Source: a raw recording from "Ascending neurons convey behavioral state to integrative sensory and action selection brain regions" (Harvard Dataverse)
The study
The authors image ascending neurons, which project from the fly's ventral nerve cord to the brain, during behaviour, and compare their activity with what the fly is doing.

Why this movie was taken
It is an excerpt of the representative video for one of 50 driver lines; different lines label different neurons and are not controls for each other. An adult female Drosophila is tethered on a spherical treadmill. SS28596 split-Gal4 drives OpGCaMP6f (cyan, calcium) and tdTomato (red, activity-independent); overlap looks whitish. Top: side camera, fly facing right, scale unknown. Bottom: simultaneous two-photon cross-section of axons in the neck connective, about 0.20 µm/pixel horizontally, vertical scale unknown. White outlines and magenta numbers (0-5) are burned-in axon ROI marks, not fluorescence. The excerpt lasts 0-9.97 s at 30 frames/s; the two-photon image updates only about 4.3 times/s. A CO2 puff comes from a needle in front at 7.7-8.3 s (±0.2 s). The video is compressed and shrunk, not dF/F; speckle is noise and may mask small changes, and black margins are probably padding or motion correction.

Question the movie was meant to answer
Does fluorescence in the marked axons change over time, and if so, how does it relate to the fly's behaviour or the puff?

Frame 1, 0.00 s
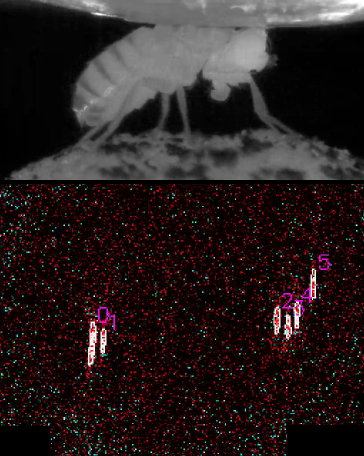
The ascending neurons in this preparation carry news of the body to the brain: their cell bodies and dendrites lie in the ventral nerve cord, where leg and body circuits run, and their axons climb through the neck connective, which is imaged here in cross-section. SS28596 labels a small set of them, marked as two axon profiles on one side of the connective and four on the other; some marks could be branches of one cell. When such a neuron fires, voltage-gated channels let calcium into the axon and OpGCaMP6f brightens within a fraction of a second, then fades more slowly. tdTomato does not report calcium, so it shows where the axons are and exposes tissue movement. The experiment asks whether calcium rises when the tethered fly walks, grooms, moves its proboscis, or meets the later CO2 puff.

At present the axons appear to be at low calcium: tdTomato fills the marked profiles, whereas OpGCaMP6f specks in and just around them are only about two to three times denser than in the nearby tissue. That faint excess is probably the indicator's dim resting fluorescence, though weak activity could be hidden in it. The fly seems to be standing, its legs planted on the ball and what is probably the proboscis hanging below the head, but a single frame cannot exclude movement.

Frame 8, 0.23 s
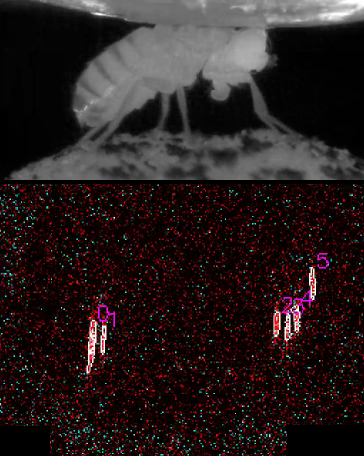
The fly stays in quiet stance and its labelled ascending neurons stay at low calcium. All visible legs keep the same footholds, the ball's surface pattern does not turn, and the probable proboscis keeps its position, which supports the earlier reading of standing. Standing is not an inactive state for the nerve cord, since leg motor neurons must keep muscles tensed and leg proprioceptors probably keep signalling load and joint angle. If these neurons receive that input, it is not driving a calcium rise large enough to see here.

The connective was sampled afresh only once in this interval. In that new sample tdTomato still marks all six profiles, with slightly altered outlines, while OpGCaMP6f does not stand out within them on either side. Because tdTomato is indifferent to calcium, the altered outlines more likely reflect small tissue movement or noise than firing. This gives a provisional resting reference for later behaviour.

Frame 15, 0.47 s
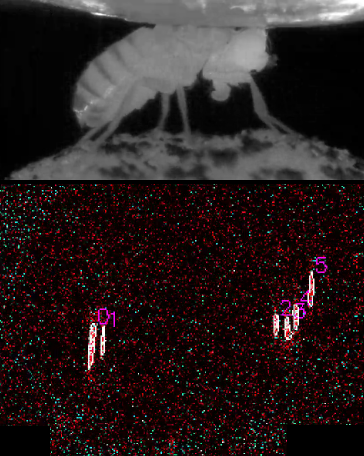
The fly holds the same stance, and its ascending neurons show no detectable calcium rise. The feet, the ball and the probable proboscis keep their positions throughout. In the one fresh sample of the connective, taken at the end of the interval, OpGCaMP6f around the six axon profiles stays at or below its faint resting level on both sides.

The profiles' outlines shift and change length by unequal amounts, and the tdTomato filling of profile 2 looks smaller. Since tdTomato does not sense calcium, this probably reflects slight deformation or movement of the soft connective through the imaging plane, or noise in tracing thin axons, rather than a neural response.

The repeated low reading strengthens the resting reference: holding posture alone has not visibly recruited these neurons. Silence is not proven, however, because sparse or steady low-rate firing could leave calcium too low to see here.

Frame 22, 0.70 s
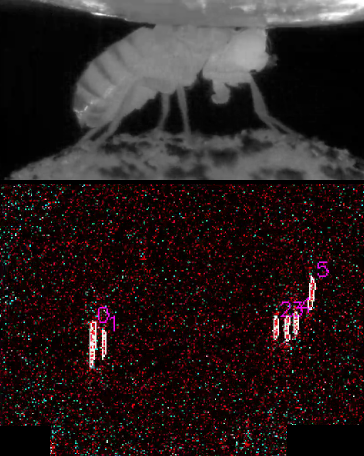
The fly goes on standing, but its mouthparts may have begun to move slightly, and its labelled ascending neurons show no lasting calcium rise. All visible feet keep their footholds and the ball does not turn, while late in the interval the probable proboscis hangs a little lower and its stalk looks thicker. This could be a slight extension driven by proboscis motor neurons, which lie in the brain rather than the nerve cord, though the shift is small and needs later frames to confirm it.

In the single fresh sample of the connective, at the end of the interval, OpGCaMP6f specks around 0-1 are somewhat denser than in the three samples before, while the four-axon side stays at its resting level. One sample of so noisy a signal is not evidence of firing, and it comes so soon after the possible proboscis movement that a delayed calcium signal could also be missed. tdTomato now fills profile 2 more fully again, so its earlier shrinkage was transient, which supports tissue movement or noise over any lasting change in the axon.

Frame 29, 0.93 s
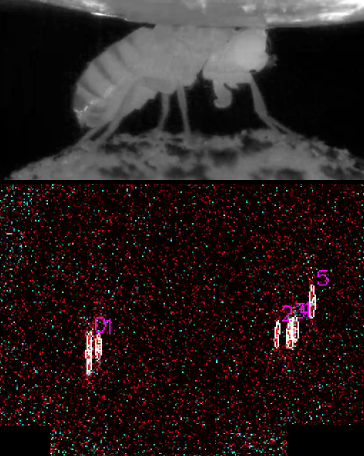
The fly is extending its proboscis a little further while still standing, which confirms the tentative movement noted at 0.70 s. The stalk lengthens gradually and the tip drops away from the head, while all visible feet hold their footholds and the ball does not turn. Brain motor neurons probably drive this partial extension, leaving the legs' postural control undisturbed; nothing visible shows what triggered it.

In the single fresh sample, at the end of the interval, all six axon profiles have moved in the same direction along the connective's depth by similar amounts, and profiles 3 and 4 lie closer together. A shift shared by both sides points to the connective itself moving, perhaps pulled by head muscles or by pressure changes as the proboscis extends, although one coincidence cannot establish that link. OpGCaMP6f lies within its resting range on both sides, and the denser specks around 0-1 at 0.70 s have thinned again, so this small extension has not visibly recruited the labelled neurons so far.

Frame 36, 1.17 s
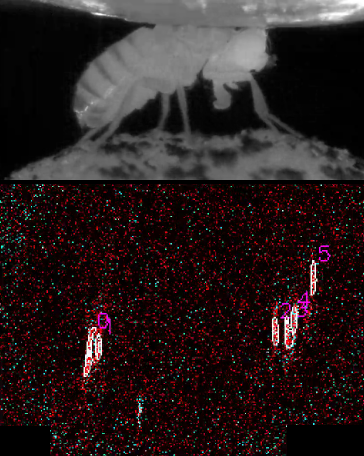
The fly keeps its proboscis partly extended and begins to adjust a front leg, probably a small change of reach or load rather than a step. One foreleg's lower segments slide slightly forward and separate from the other foreleg, while the middle and hind feet stay planted and the ball does not turn. The proboscis drops only marginally further.

The single fresh sample, at the end of the interval, shows the connective deforming unevenly: profile 5 shifts strongly, profile 4 separates from 3, and profile 0 tilts, while 1 and 2 move little. Neck or foreleg muscle activity may be pulling on it. A compact spot with both OpGCaMP6f and tdTomato appears between the two sides, outside all marked axons. Signal in both channels suggests that tissue or debris has moved into the plane, rather than a calcium rise alone. A few OpGCaMP6f specks lie around profiles 3 and 4, too sparse to count as activity until a later sample repeats them.

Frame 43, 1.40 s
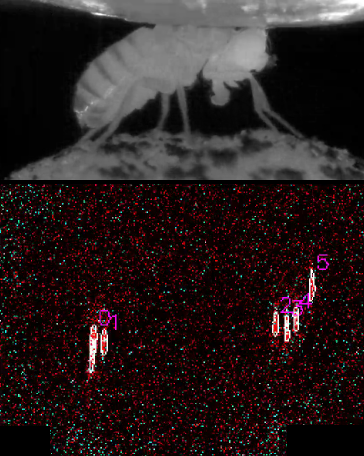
The fly is partly reversing its proboscis extension while it continues the foreleg adjustment, and its ascending neurons still show no clear calcium rise. The proboscis tip lifts slightly toward the head, and the small projections beside its base, probably the maxillary palps, separate. The forelegs spread a little further apart while the other visible feet stay planted and the ball does not turn, so this remains a postural adjustment rather than walking.

The single fresh sample, at the end of the interval, shows profile 0 more upright and separated from 1, profiles 3 and 4 apart, and profile 5 shifted back toward its neighbours: the connective is again deforming unevenly, perhaps under neck or foreleg muscle forces. The compact two-channel spot has gone, which fits material passing through the plane. The OpGCaMP6f specks near 3 and 4 do not persist, weakening any case for activity there. The whitish stretch in profile 0 lies where its outline converges, so it cannot be read as calcium.

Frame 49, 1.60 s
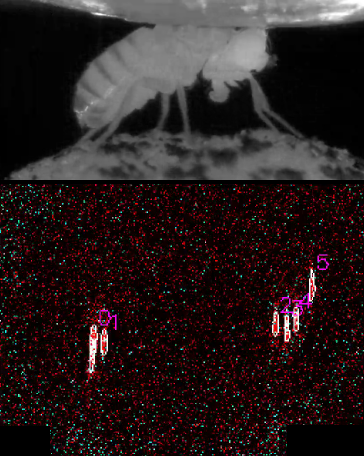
The fly goes on drawing its proboscis back toward the head, extending the reversal noted at 1.40 s. The tip rises slowly and steadily while the stalk shortens, with no sudden snap, so the fly is probably relaxing the partial extension or gently engaging retractor muscles, again under brain motor neurons. The movement remains small and never resembles a full feeding extension. The forelegs have stopped spreading and now hold their new positions, the middle and hind feet stay planted and the ball does not turn, so the foreleg adjustment appears to have ended in a settled stance.

How the ascending neurons respond to this retraction cannot be judged yet: the connective was not sampled afresh in this interval, and the same image persists, down to its background specks. Unchanged OpGCaMP6f and axon positions here are therefore not evidence of continued silence or of a still connective; the next sample must provide that test.

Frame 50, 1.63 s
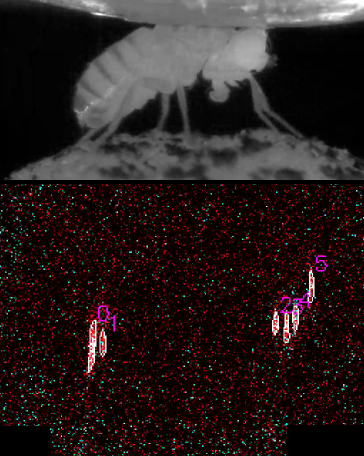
The fly holds the settled stance with its proboscis partly drawn back. Over this thirtieth of a second, neither its feet, its proboscis nor the ball moves measurably. The connective has now been sampled afresh, giving the test missing at 1.60 s: the ascending neurons show no convincing calcium rise after the slow proboscis retraction and foreleg adjustment. OpGCaMP6f decays over hundreds of milliseconds, so a strong burst during those movements should probably still be visible, though a weak one could be lost in noise.

A few OpGCaMP6f specks do lie inside profile 1, but similar specks are scattered across the background and its neighbour 0 shows no matching rise, so they would have to persist or grow to count as firing. tdTomato still fills profile 1, while the outline of profile 0 is longer and tilts again. With the body outwardly still, this probably reflects small residual tissue movement or uncertain tracing of a thin axon rather than activity.

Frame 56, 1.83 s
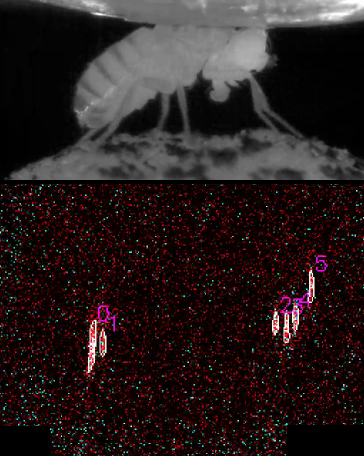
The fly has stopped moving its mouthparts and simply holds its stance. The proboscis stays partly drawn back, so the slow retraction followed through 1.60 s has ended short of full withdrawal. Its motor neurons are probably now holding this position, or the muscles and cuticle rest there passively. The forelegs keep their new reach, the other visible feet stay planted and the ball does not turn, which supports the view that the foreleg adjustment was a brief postural correction rather than the start of walking.

The ascending neurons' calcium during this pause is unknown, because the connective was not sampled afresh and the image from 1.63 s persists, speckle included. The OpGCaMP6f specks in profile 1 therefore have not been shown to last. The next sample, taken after this still period, should show whether they were noise or a weak signal.

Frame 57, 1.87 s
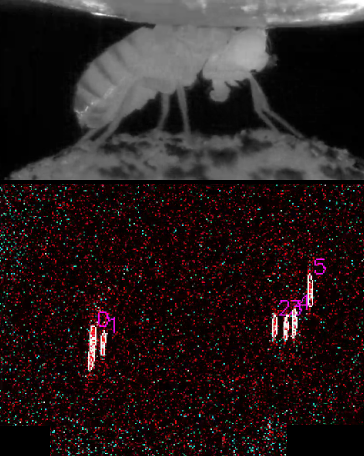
The fly stays in settled stance, and its ascending neurons remain at low detectable calcium. Feet, ball and partly drawn-back proboscis do not move over this thirtieth of a second, but the connective is sampled afresh, giving the test awaited at 1.83 s. The OpGCaMP6f specks in profile 1 have not persisted: tdTomato dominates there again, so they were probably noise, although a very weak, brief signal cannot be excluded. A few pale specks in profile 4 are no denser than the background and touch its outline, so they are not evidence of firing.

Profiles 2, 4 and 5 have shifted slightly in the same direction, whereas 0 and 3 are traced shorter. With the body outwardly still, the connective is probably settling or being moved by muscles or fluid that the side view cannot show; tracing noise may explain the unequal lengths. Holding posture after the movement again recruits no visible response.

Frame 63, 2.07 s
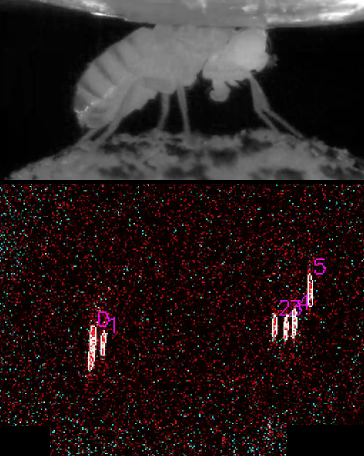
The fly keeps its settled stance: its feet hold the same footholds, the ball does not turn, and the proboscis stays partly drawn back with no further extension or retraction. Outward stillness has now lasted since about 1.6 s, so the earlier foreleg and proboscis movements look like a brief, self-limited adjustment. Leg motor neurons are probably supplying steady postural tension, while the proboscis may be held by its muscles or simply rest there passively.

The connective was not sampled afresh, since even the background speckle from 1.87 s persists, so the unchanged OpGCaMP6f and axon positions add no evidence about the ascending neurons. The low calcium seen at 1.87 s remains the latest measurement, and a response that began afterwards would not yet show.

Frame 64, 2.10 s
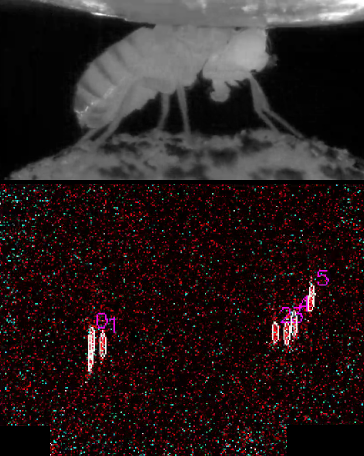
The fly holds its settled stance, and its ascending neurons still show no clear calcium rise. Feet, ball and partly drawn-back proboscis do not move over this thirtieth of a second, but a fresh sample of the connective arrives. OpGCaMP6f stands out in none of the six axon profiles, while tdTomato still marks them, most strongly in 2 and 5 and more patchily in 4. Low calcium has now been read in successive samples through the outward stillness, so quiet stance still recruits no visible response, although weak firing could be hidden.

The four-axon side of the connective has shifted along the depth axis, profile 5 most, with 3 and 4 now touching, whereas 0 and 1 hardly move. This one-sided displacement without visible leg or proboscis motion fits local deformation, perhaps from neck muscles, gut or hemolymph pressure that the side view cannot show. It weakens any simple link between connective movement and the earlier proboscis extension.

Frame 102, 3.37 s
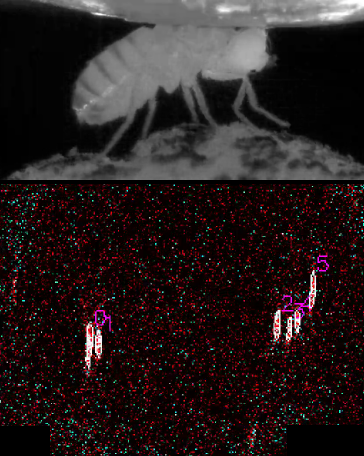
The fly goes from quiet stance to unsteady stepping, pushing alternately backward and forward, and its ascending neurons still show no clear calcium rise. The proboscis first extends again, further by 2.53 s, while feet and ball are still. Stepping starts at 2.67 s, as the proboscis begins to draw back, and by 2.93 s the proboscis is folded under the head. After a brief forward twitch the ball's upper surface turns toward the head (2.73-2.87 and 3.10-3.23 s), which means the legs are pushing the body backward; in between, and again from 3.30 s, it turns toward the abdomen, as in forward walking. In other flies moonwalker descending neurons become active before such backward episodes (PMC6197219); whether they act here is unknown, and the trigger is not visible.

The sample at 2.80 s, the first after stepping began, shows both sides of the connective strongly displaced the same way in depth, with profile 2 shrunken; they partly return at 3.03 s and are back near their resting depth at 3.27 s. Stepping, neck muscles or body pressure probably move the tissue. OpGCaMP6f around the axons stays in its resting range in these three samples, while tdTomato still marks most profiles, so a weak or delayed response remains possible.

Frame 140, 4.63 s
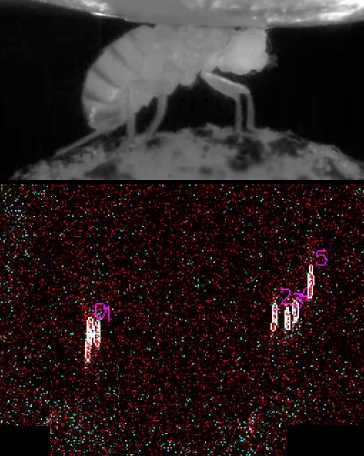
The fly swings between backward and forward walking, then stops with its abdomen curled down, and the two-axon side gives a weak candidate calcium rise. Forward steps end at about 3.47 s. The ball's surface then turns slowly (3.57-3.67 s) and rapidly (3.77-4.00 s) toward the head as the fly walks backward, with a foreleg held forward off the ball at 3.80-4.00 s. Forward walking returns at 4.07-4.30 s, and a second strong backward push follows at 4.33-4.50 s. During and after it the forelegs bend under the head, one hind leg stretches far back, and the abdominal tip flexes ventrally until 4.63 s, when the ball is nearly still. In backward walking the hind legs lead and supply a power stroke (PMC7710706), so the reaching hind leg fits a retreat; the abdominal flexion is probably part of that posture, though its function is a guess.

In four successive samples, 3.73-4.43 s, OpGCaMP6f specks around 0-1 are about three to four times denser than the local background, against about twice during standing, while tdTomato there is unchanged. Movement through the plane should alter both, so weak firing is plausible, but the rise barely exceeds resting noise. The sample from 4.43 s is still shown at 4.63 s, so any response to the abdominal bend remains unmeasured.

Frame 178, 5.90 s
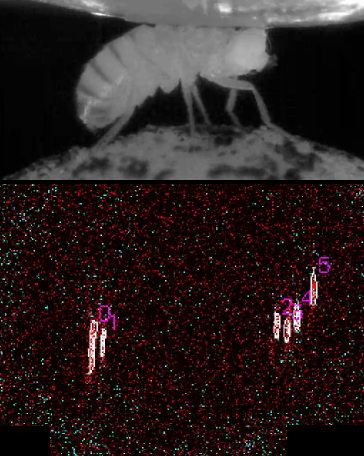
The fly leaves its curled stance for another backward push and then forward walking, and OpGCaMP6f around its axons stays slightly raised until the walking wanes. A middle leg shifts at about 4.83 s while the ball turns a little toward the head. By 5.07 s a foreleg swings forward clear of the ball, and at 5.10-5.23 s the ball turns strongly toward the head: the fly walks backward. It then walks forward, with brief pauses, until 5.67 s, the forelegs drawn back and flexed by 5.47 s and one reaching far forward by 5.70 s. The ball is almost still from 5.70 s. The abdomen nearly straightens at 5.03 s, curls again during and after the backward push, most at about 5.43 s, then unfolds; the proboscis stays folded. The repeated pairing suggests that curling belongs to the retreat posture.

The sample at 4.67 s is the first after the abdominal bend. In it and the three that follow, to 5.37 s, OpGCaMP6f specks on the four-axon side are modestly denser than at rest, while tdTomato there is no brighter; by 5.83 s both sides are back at their resting level. This could be weak walking-related firing, but it is small, and 3 and 4 press together at 5.13 s as muscle forces probably deform the tissue.

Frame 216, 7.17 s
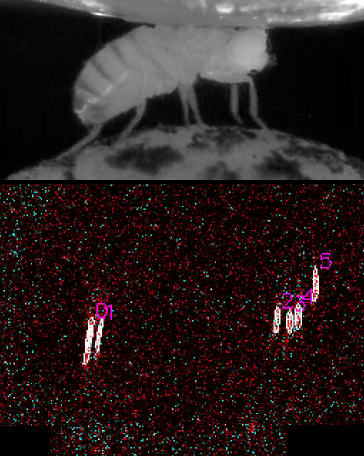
The fly breaks into its most vigorous walking so far, and its ascending neurons give their strongest candidate calcium rise yet. After a forward twitch at 6.07 s the ball turns very fast toward the head (6.17-6.30 s, backward), then fast toward the abdomen (6.33-6.73 s, forward), then backward again from 6.77 s, with forelegs held out in repeated swings. The abdomen has been straight since 6.10 s; at 7.17 s all visible feet are on the ball.

Four successive samples, 6.07, 6.30, 6.54 and 6.77 s, show 0-1, and more compactly 3-4, filled with dense two-channel signal. OpGCaMP6f specks also thicken just outside the outlines, to about four times the local density around 0-1 in three of them, while tdTomato there stays within its resting range. Around 0-1 the signal is back at rest in the next sample, 7.00 s, when the pairs have separated. Crowded outlines cannot make specks outside themselves, and a change of plane should alter tdTomato too, so walking has probably recruited these neurons, perhaps through leg sensory or motor circuits. Both walking directions fall within the rise, so it does not report one direction. Caution remains, because the onset and loss coincide with the profiles pressing together and parting, and the fall within one sample is fast. Profiles 2 and 5 show no comparable filling. All this precedes the CO2 puff.

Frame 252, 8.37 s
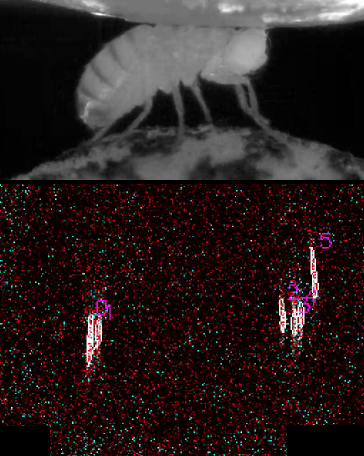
The fly makes another backward push around the start of the CO2 puff, then almost stops travelling for much of it. It steps briefly forward at 7.30-7.43 s, curls its abdomen with the hind legs reaching far back by 7.57 s, and turns the ball strongly toward the head from 7.53 to 7.87 s. This began before the nominal puff onset and resembles earlier pushes, so CO2 need not have caused it. From about 7.90 to 8.27 s the ball barely turns, although the legs still move: a foreleg is raised at 7.93-7.97 s, and a hind leg is flung back clear of the ball at 8.23 s. Slow forward stepping resumes from 8.30 s. The near-stop could be a response to CO2 or air movement, but one puff cannot show this, since the fly has stopped between bouts before.

On the four-axon side OpGCaMP6f specks, mostly around 2-4, are already denser than at rest at 7.23 and 7.47 s, before the puff, and remain so to 8.17 s, while tdTomato there is no brighter. This candidate rise therefore did not start with CO2 and does not visibly grow with it. Around 0-1 the specks are at rest until 7.47 s and denser at 8.17 s, when 0-1 and 3-4 press together and 5 lengthens. The 8.37 s image repeats that sample.

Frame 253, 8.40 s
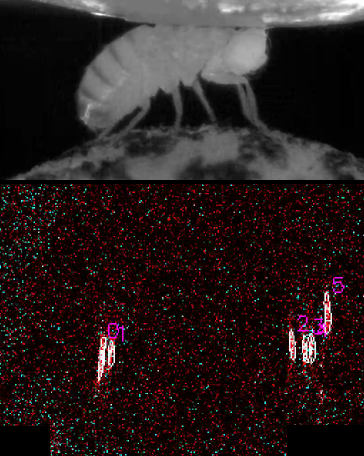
The fly is stepping forward as the puff ends, or has just ended, and the candidate calcium rise on the four-axon side has not faded. Over this thirtieth of a second the ball's surface turns toward the abdomen, a forefoot and one middle foot slide backward as in forward stance, and a hind foot and the other middle foot move forward as in swing. The near-stop during the puff was therefore brief, and CO2 has not silenced the stepping circuits.

In the fresh sample OpGCaMP6f specks in and around 2-4 are still about three times denser than the local background, as at 8.17 s, while tdTomato there is unchanged. All six profiles have meanwhile shifted together in depth and sideways, probably as stepping or neck muscles pull the connective. A signal that stays with the axons through such a shift is harder to blame on tissue slipping through the plane, so weak continued firing is plausible. Around 0-1 the specks are slightly thinner than at 8.17 s. Because the rise on the four-axon side was present before the puff, a CO2 response remains unproven.

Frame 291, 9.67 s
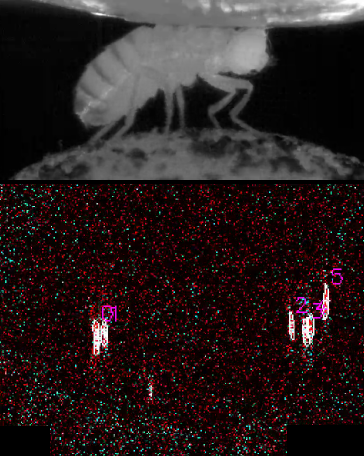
The fly stops after the puff and partly extends its proboscis, then folds it away as it breaks into a long forward run; OpGCaMP6f falls to rest in the pause and rises again late in the run. Slow forward stepping ends by 8.73 s, and the proboscis, emerging from about 8.67 s, is out through 8.77-8.97 s while the ball is still. It retracts as the ball starts turning at 9.00 s and is folded by 9.13 s. The run lasts to the end of the interval, with a foreleg held off the ball at 9.47 s and both forefeet down by 9.67 s. The same sequence preceded walking near 2.7-2.9 s, so brain and nerve cord circuits may favour either mouthpart movement or stepping, and the extension need not be a response to CO2.

In the samples at 8.63 and 8.87 s OpGCaMP6f around the axons is at its resting level on both sides, so the raised signal on the four-axon side has gone as the fly stops. It is still at rest on that side at 9.33 s, in fast walking, but at 9.57 s it rises on both sides, most around 0-1, where the pair also crowds. Its coupling to walking is therefore loose. A two-channel spot between the sides at 9.67 s recalls the one at 1.17 s, probably material moving into the plane.

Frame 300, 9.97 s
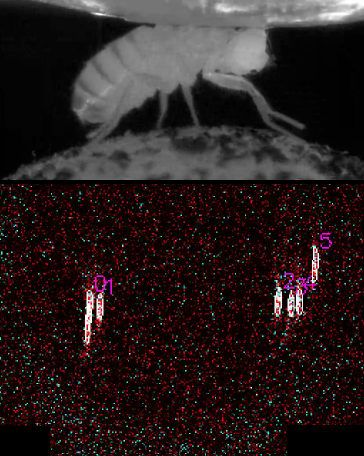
The fly breaks off its forward run and lifts both forelegs together, probably as a brief head-directed reach or grooming attempt; rubbing is not clearly seen. One foreleg swings forward by 9.74 s, the other follows by 9.77 s, and both are raised close to the front of the head at 9.80 s. They then sweep forward and down, one reaching the ball by 9.97 s. The middle and hind legs support the body and rock it: the ball turns toward the head until 9.87 s, carrying the planted middle feet forward, then turns back toward the abdomen. Nerve cord circuits seem to free the forelegs while the rear legs keep their grip and push.

The only fresh sample comes at 9.80 s, too early to capture a delayed response. All six axons shift together and 0-1 and 3-4 separate, probably as the connective moves. OpGCaMP6f specks on the four-axon side, mostly in and around 2-4, are denser here than in any earlier sample, at over three times the local background, while tdTomato there is no brighter. Crowding cannot explain this, so calcium has probably risen on that side; 0-1 are at rest. As the signal was already raised during walking at 9.57 s, the foreleg lift need not be its cause.

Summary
Ascending neurons carry signals from nerve cord leg and body circuits to the brain through axons in the neck connective. OpGCaMP6f should brighten there when they fire, while tdTomato marks axon position.

The fly stood until about 2.63 s, with a small proboscis extension and retraction (about 0.70-1.63 s), a foreleg adjustment (about 1.17-1.40 s) and a larger extension from about 2.2 s. From 2.67 s it walked in short bouts that alternated between backward and forward, with the strongest backward pushes at 3.77-4.00, 4.33-4.50, 5.10-5.23, 6.17-6.30, 6.77-7.20 and 7.53-7.87 s. The ball was almost still for much of the CO2 puff (7.90-8.27 s), while a foreleg was raised and a hind leg flung back. The fly then stepped slowly forward, paused with its proboscis out (8.77-8.97 s), ran forward and raised both forelegs at 9.80 s.

OpGCaMP6f was faint but above background at rest. It rose modestly around the axons in several later samples without a matching tdTomato rise. The connective repeatedly shifted and deformed, so these signals need caution.

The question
This movie answers the question partly. OpGCaMP6f around the axons does change. Quiet stance and the first steps (to 3.50 s) stayed close to the resting level. Around 0-1 it was weakly raised at 3.73-4.43 s and most clearly at 6.07-6.77 s, in vigorous walking, then again at 8.17 and 9.57 s. Around 2-5 it was raised on and off from about 4.2 s, most at 6.07, 6.77, 7.23-7.47, 8.17-8.40 and 9.57-9.80 s, and returned to rest in pauses (5.83 and 8.63-8.87 s). tdTomato beside the axons did not rise with it, so weak, walking-related firing is probable, although the profiles often crowded at the same time. The link is loose: the signal followed neither speed within walking nor direction, and it was at rest on the four-axon side in fast walking at 9.33 s. The rise on the four-axon side preceded the puff and did not grow visibly with it, so a CO2 response is not shown. Slow sampling, noise and outlines covering thin axons limit the reading; dF/F traces are needed.

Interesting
First, the proboscis extended when the ball was still and folded as stepping began or resumed (2.67-2.93 and 9.00-9.13 s). Feeding and walking circuits may inhibit each other. I am fairly sure of the sequence, but not of the mechanism. Tracking many bouts, then activating proboscis or walking neurons, would test it.

Second, the connective deformed unevenly even during outward stillness (profile 5 at 2.10 s) and jumped as walking began (2.80 s). Neck muscles, gut or hemolymph pressure may move it. The movement is clear, its cause is not. Faster volumetric tdTomato imaging with neck muscle recording or gut imaging would help.

Third, the abdomen flexed ventrally around several backward pushes (4.47-4.63, 5.17-5.57 and 7.40-7.60 s) and straightened in between (5.03 and 6.10 s), while the hind legs reached far back. Moonwalker descending neurons become active before backward walking in other flies (PMC6197219), and curling may belong to such a retreat rather than to egg-laying. I am fairly sure of the timing, but the function is a guess, and not every push had a curl. Silencing moonwalker neurons or abdominal motor neurons would test it.

